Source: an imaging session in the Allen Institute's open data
# A see-saw, a slow wave and an echo: inhibition in the visual cortex of a mouse still learning its task

Inhibitory neurons are often pictured as a blanket that thickens and thins with cortical activity. In this hour of recording, much of the inhibitory population did behave that way, rising with each picture and with each bout of running. Three things stood out from the blanket.

First, the picture on the screen set the balance between two groups of inhibitory cells. Two of eight photographs tipped it one way and the other six tipped it back, and the tilt lasted as long as the picture kept recurring. Second, the activity of 39 cells near the surface swelled and subsided in slow waves that neither pictures nor measured behaviour could predict well. Third, when the mouse sat still, about half of all cells became active a second time after the picture had gone. In the 39 wave cells this echo dwarfed the response to the picture itself.

## The circuit and the experiment

The upper layers of primary visual cortex hold several families of inhibitory neuron. From other work, parvalbumin cells inhibit the bodies of excitatory neurons, and somatostatin cells inhibit their dendrites. VIP cells, named for a peptide they make, are recruited by running and inhibit somatostatin cells, which inhibit them in return. Neurogliaform cells and their relatives, common in layer 1, supply slow inhibition to the topmost dendrites.

In this 110-day-old female, the calcium indicator jGCaMP8s was targeted to all these families at once. They could therefore be watched side by side, but not told apart, and every family name attached to a group below is a guess. Eight planes, 40 to 290 µm deep and 400 µm wide, were each imaged about 11 times a second. They yielded 384 distinct cell bodies that stayed in view. Activity is given as percentage change in fluorescence from a cell's baseline.

The head-fixed mouse stood on a running disc and watched one photograph flash repeatedly, for 250 ms at a time with 500 ms of grey in between. Licking when the photograph changed earned water. There were 4,797 flashes and 128 changes among eight pictures, here called A to H.

The mouse was far from expert. It aborted 796 of 938 trials by licking early, so one picture sometimes repeated for over a minute. It caught 24% of changes in the first third of the hour and 81% afterwards. Part of that gain was eagerness, since licking at comparable unchanged flashes rose from 15% to about 40%. Meanwhile its mean speed fell from 8.6 to 2.6 cm/s between the first and last thirds.

## A superficial ensemble moves in slow waves

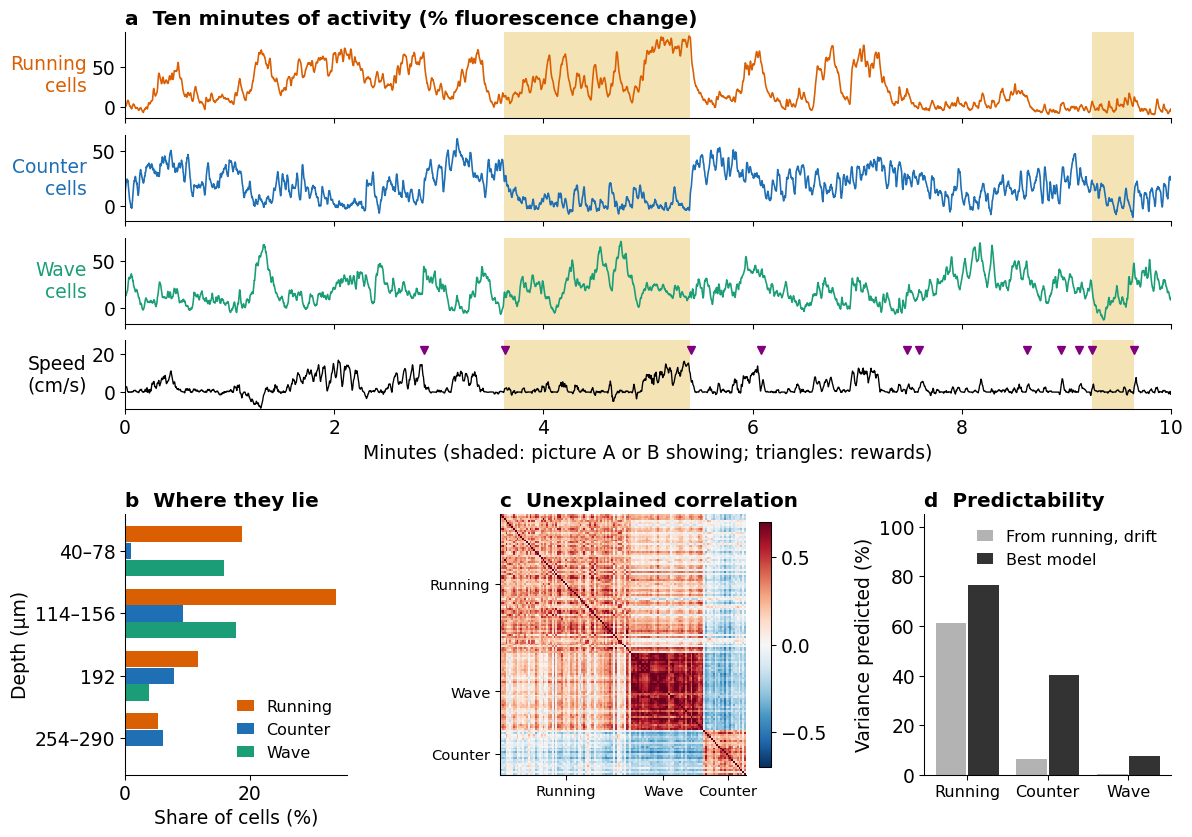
Most cells shared one broad fluctuation, which carried 28% of the variance in activity from flash to flash. Running raised the activity of 330 cells and lowered that of only 16. Within this common tide, three groups, together about a third of the cells, could be recognised by which cells fluctuated together.

The 71 "running cells" lay mostly above 160 µm, and their activity quadrupled from 10% at rest to 38% during running. They are one end of a continuum and have no sharp boundary. The 23 "counter cells", all but one at 114 µm or deeper, responded strongly to flashes and tended to fall when other cells rose. The 39 "wave cells" were the most distinct group. Of these, 37 lay at 156 µm or shallower, and none was among the 114 cells below 250 µm.

The wave cells produced 71 large swells in the hour. A typical swell lasted 13 s at half height and came 45 s after the last, with no regular beat. Pictures, running, licking, rewards and slow drift together predicted 76% of the running cells' joint activity in held-out stretches of the session. They predicted only about a tenth of the wave cells' activity, and running predicted essentially none. The wave cells may still need something to look at, since they were quiet during the 20 s of blank screen at each end of the session.

The wave cells agreed closely with one another. With the measured influences removed, pairs of them correlated at 0.57, against 0.16 for pairs in general. When the group was picked from half of the recording, it correlated at 0.52 to 0.61 in the other half. Membership mattered more than distance. Members over 250 µm apart still correlated at 0.51, whereas a member and its nearest non-member, typically 24 µm away, reached only 0.22. Stray light or a local change in blood flow would not pick out cells in this way.

As the wave cells rose, the counter cells fell. The unexplained parts of the two group signals correlated at −0.59, equally during rest and running, while time-shifted copies never passed ±0.16. The exact figure depends on the correction for background glow from surrounding fibres, but it stayed negative (−0.21) with no correction at all.

The swells were not private. Running cells shared in them moderately (0.42), and about 40 cells outside the group, most in the top two planes, followed them at above 0.5. The wave cells are thus the core of a wider superficial fluctuation.

Their depth and coherence suggest the neurogliaform family, although only 16 of the 39 lay in the two planes shallow enough to be layer 1. Layer 1 interneurons are electrically coupled (Yao et al., 2016), and in auditory cortex somatostatin cells tightly control them (Abs et al., 2018). My guess is that the waves reflect a neuromodulatory or long-range input, perhaps a component of arousal separate from locomotion. No pupil measurement was available to test this.

## The picture tips a see-saw between two groups

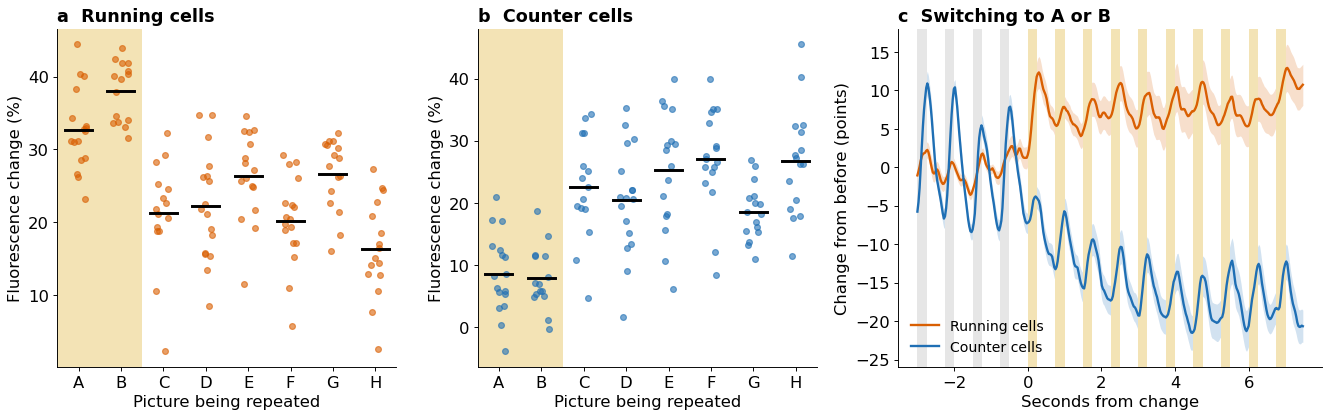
Running cells and counter cells had opposite tastes in pictures. Each dot in the figure is one unbroken series of flashes of one picture, adjusted for movement and drift. During the 32 series of A or B, running cells averaged 35% and counter cells 8%. During the 97 series of other pictures, running cells dropped to 22% and counter cells climbed to 23%. Across the eight pictures, the two groups' preferences correlated at −0.91, largely because of A and B.

The preference held in 65 of 71 running cells and 22 of 23 counter cells, though shared taste is part of what defined the groups. Many cells outside the three groups also took sides, about 80 each way.

After a change to A or B, the running cells rose on the first flash, and the counter cells' fluorescence sank over about three seconds. The new balance then held from flash to flash.

The mouse ran somewhat faster during A and B, but that does not account for the tilt. With the mouse motionless, running cells stood at 19% for A or B and 7% for the rest, while counter cells stood at 4% and 17%. The tilt appeared in both halves of the hour and in uncorrected fluorescence. Cells chosen in half of the data purely for following running also preferred A and B in the other half, whereas the remaining cells on average did not.

One unrepeated event pointed the same way. When the flashes ended for good, running cells rose from 10% to 51% and counter cells fell from 24% to zero, although the mouse barely moved. To this pair of groups, A and B resembled an empty screen more than the other pictures did.

If running cells are VIP cells and counter cells are somatostatin cells, their mutual inhibition is a natural mechanism. Each scene would then set how much inhibition reaches the dendrites of excitatory cells. With gratings, VIP cells prefer low contrast and somatostatin cells high contrast (Millman et al., 2020), so A and B might simply be faint on this patch of cortex.

The cells outside the three groups argue against so simple an account. Their flash response was weak for A (4%) but ordinary for B (9%). It was just as weak for H (4%), which tipped the see-saw furthest the other way. Overall visual drive therefore did not set the tilt, and the photographs were not available to show which feature did.

Nor was the see-saw a simple two-way switch. Running quadrupled the running cells' activity without suppressing the counter cells, which went from 14% to 20%. Pictures moved the groups in opposite directions, but locomotion did not. Separate excitatory inputs could also produce the opposite preferences without any direct connection between the groups.

## Pictures leave an echo, strongest at rest

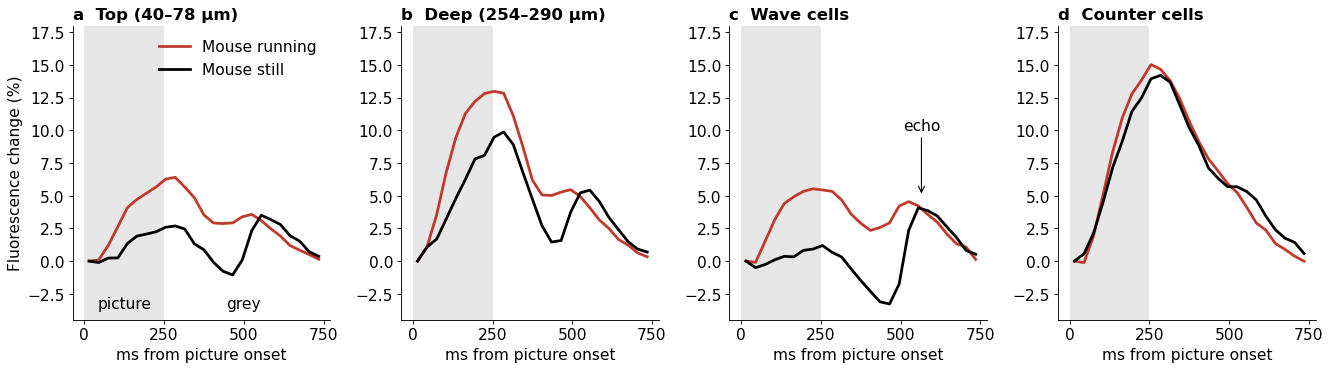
When the mouse was still, inhibitory activity did not simply fade after a flash. It fell to a trough about 450 ms after picture onset, then rebounded to a second peak near 560 ms, some 300 ms after the screen had turned grey. Fluorescence reliably rose again in 209 cells (54%) at rest, against about 70 (18%) during running. The rebound appeared at all depths and followed seven of the eight pictures, B being the near-exception.

Running strengthened the first response and weakened the echo. Averaged over all cells, the response to the picture grew from 5.3% to 9.2%. The rebound, 2.9% from trough to peak at rest, flattened into a shoulder. Part of that flattening is calcium still fading from the larger first response. With the fading allowed for, the echo persisted during running, slightly earlier and at about half its resting size.

The wave cells showed the shift most sharply, and 35 of the 39 echoed at rest. In that state they rose 1.0% with the picture, dipped below their starting level, and rebounded 6.0% from the trough. During running the figures were 5.6% and 1.5%. Locomotion thus had little effect on how active these cells were, but it moved their main burst from the grey interval to the picture, about a third of a second earlier. Counter cells again stood apart. Only one of the 23 showed an outright rebound, and their flash response looked much the same in both states.

The echo was equally large early and late in the hour. It survived full subtraction of background glow, and it appeared in spiking inferred from the calcium signal. Cells seen in two focal planes showed matching echoes in both, which argues against tissue movement.

The two peaks lay about 280 ms apart in fluorescence and 360 ms apart in inferred spiking, equivalent to one cycle at roughly 3 Hz. Visual stimuli, especially familiar ones, are known to set off oscillations of about 3 to 5 Hz in mouse visual cortex (Gao et al., 2021, and work reviewed there). The echo may be one cycle of such ringing, a pause and rebound arising within the cortex or in its loop with the thalamus. It could also be a delayed response to the picture's disappearance. Flash duration never varied and the next flash always came soon, so this session cannot separate the two.

## Nearly every cell follows the flashes, and broad tuning still identifies the picture

Cells that ignored the screen were nearly absent, although silent cells would be dim and easily missed. The activity of 383 of the 384 was locked to the flash cycle, and 377 remained so under the harshest background correction. Flashes excited 354 cells (311 under that correction) and suppressed 12. The drive grew with depth, from a median of 3.3% in the top two planes to 9.8% in the bottom three. This probably reflects more parvalbumin cells and stronger feedforward excitation lower down.

Activity was dense. Cells wandered continuously around a raised level, and only three had the strongly skewed traces (skewness above 2) that mark rare, isolated bursts. The typical excited cell gave more than half its best response to five of the eight pictures. Its sparseness was 0.18, on a scale where 0 means equal responses to all pictures and 1 means a response to only one.

Broad tuning still carried a great deal of information. The activity of 379 cells depended on which picture was repeating. The population's inferred spiking identified the picture on 98% of held-out flashes, where chance is about 13%. Even the 101 most superficial cells reached 78%. Each interneuron probably pools many excitatory neighbours and inherits a small but stable bias from them.

The population also appeared to remember. On the first flash after a change, its fluorescence pattern still matched the old picture 70% of the time. But inferred spiking already matched the new picture 98% of the time, so the apparent memory is most likely lingering calcium.

Anticipation was scarce. In well-trained mice, VIP cells are suppressed by familiar pictures and ramp up before each flash, whereas novel pictures excite them (Garrett et al., 2020). Here only 18 cells brightened late in the grey interval, though fading calcium could hide weak ramps, and most running cells were weakly excited by flashes. If they are VIP cells, they looked closer to the novel-picture pattern. How often this mouse had seen the pictures before is unknown.

## A change doubles the response, whether or not the mouse reports it

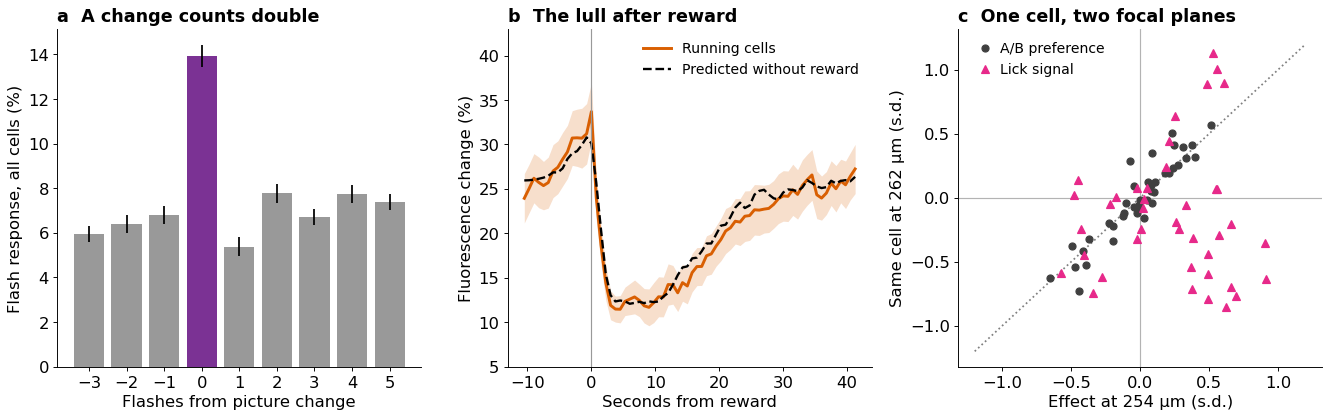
The first flash of a new picture evoked 13.9% on average, against 6.8% for the flash before it. With picture identity and running taken into account, 280 cells responded more to a change and none responded reliably less. The average excess was gone by the next flash. Wave cells tripled their response, from 3.1% to 9.3%, while counter cells gained only about a third, from 12.3% to 16.5%.

Missed changes, most of them early in the hour, evoked 13.0% and detected ones 14.9%. That small gap vanished once picture, running and time in the session were allowed for. The local circuit therefore registered changes on which the mouse failed to act, and a weak average response in these cells does not explain the misses.

The simplest mechanism is adaptation in excitatory inputs, nearly complete after one flash and bypassed when a new picture recruits fresh ones. The counter cells' weaker preference for change would fit the facilitating synapses known to drive somatostatin cells.

## Reward brings a long lull, largely predicted by what the mouse does next

After a reward, 214 cells became less active and 27 more active. Running cells fell from 29% to 13% within about three seconds and took some 20 s to recover halfway. Missed changes produced no such drop.

This looks like a lasting reward signal, but the mouse also slowed, from 6.1 to 2.8 cm/s, and stayed slow for many seconds. Movement, licking, picture identity and drift predicted 15.6 of the 16.7 points of decline in held-out data, and no individual cell kept a reliable effect beyond that prediction. Drinking partly stands in for reward there, but running and drift alone predicted 11.5 points. On the 25 rewards that found the mouse already nearly still, the drop was only about 3 points. The probable mechanism is withdrawal of the drive that accompanies locomotion.

In an auditory task, reward rapidly activates most VIP cells across the cortex (Szadai et al., 2022). The running cells showed no such burst on average. A brief one could have been hidden, because reward, the change response and licking all fell within the same second.

## Apparent lick cells are most likely moving tissue

Sixteen deep cells formed a convincing fourth group that brightened at the start of licking bouts. Two imaging planes happened to lie only 8 µm apart, so 40 cells were seen twice, and a real signal should agree between the two views. Preference for pictures A and B agreed at a correlation of 0.93, the echo at 0.85 and the lull after reward at 0.87.

The lick signal, although highly repeatable within a plane, agreed at only 0.04. In 23 of the 40 cells it had opposite signs in the two planes. A cell cannot fire more and less at once, but it can slide out of one focal plane and into another. The brain most likely shifted vertically when the mouse licked, and any true fast lick response in these deep cells is buried beneath that shift. The average activity of the running, counter and wave groups was essentially unrelated to this movement, with correlations below 0.1.

## What this hour adds

In this one mouse, upper-layer inhibition varied in at least three separable ways. Its overall level and its timing within each flash cycle changed with locomotion. The picture set the balance between two opposed groups. An unidentified slow influence moved many superficial cells, and one tight ensemble above all, against one of those groups. Molecular identification of these same cells would test the guesses offered here: that running cells are mainly VIP cells, counter cells somatostatin cells, and wave cells neurogliaform cells or their relatives.

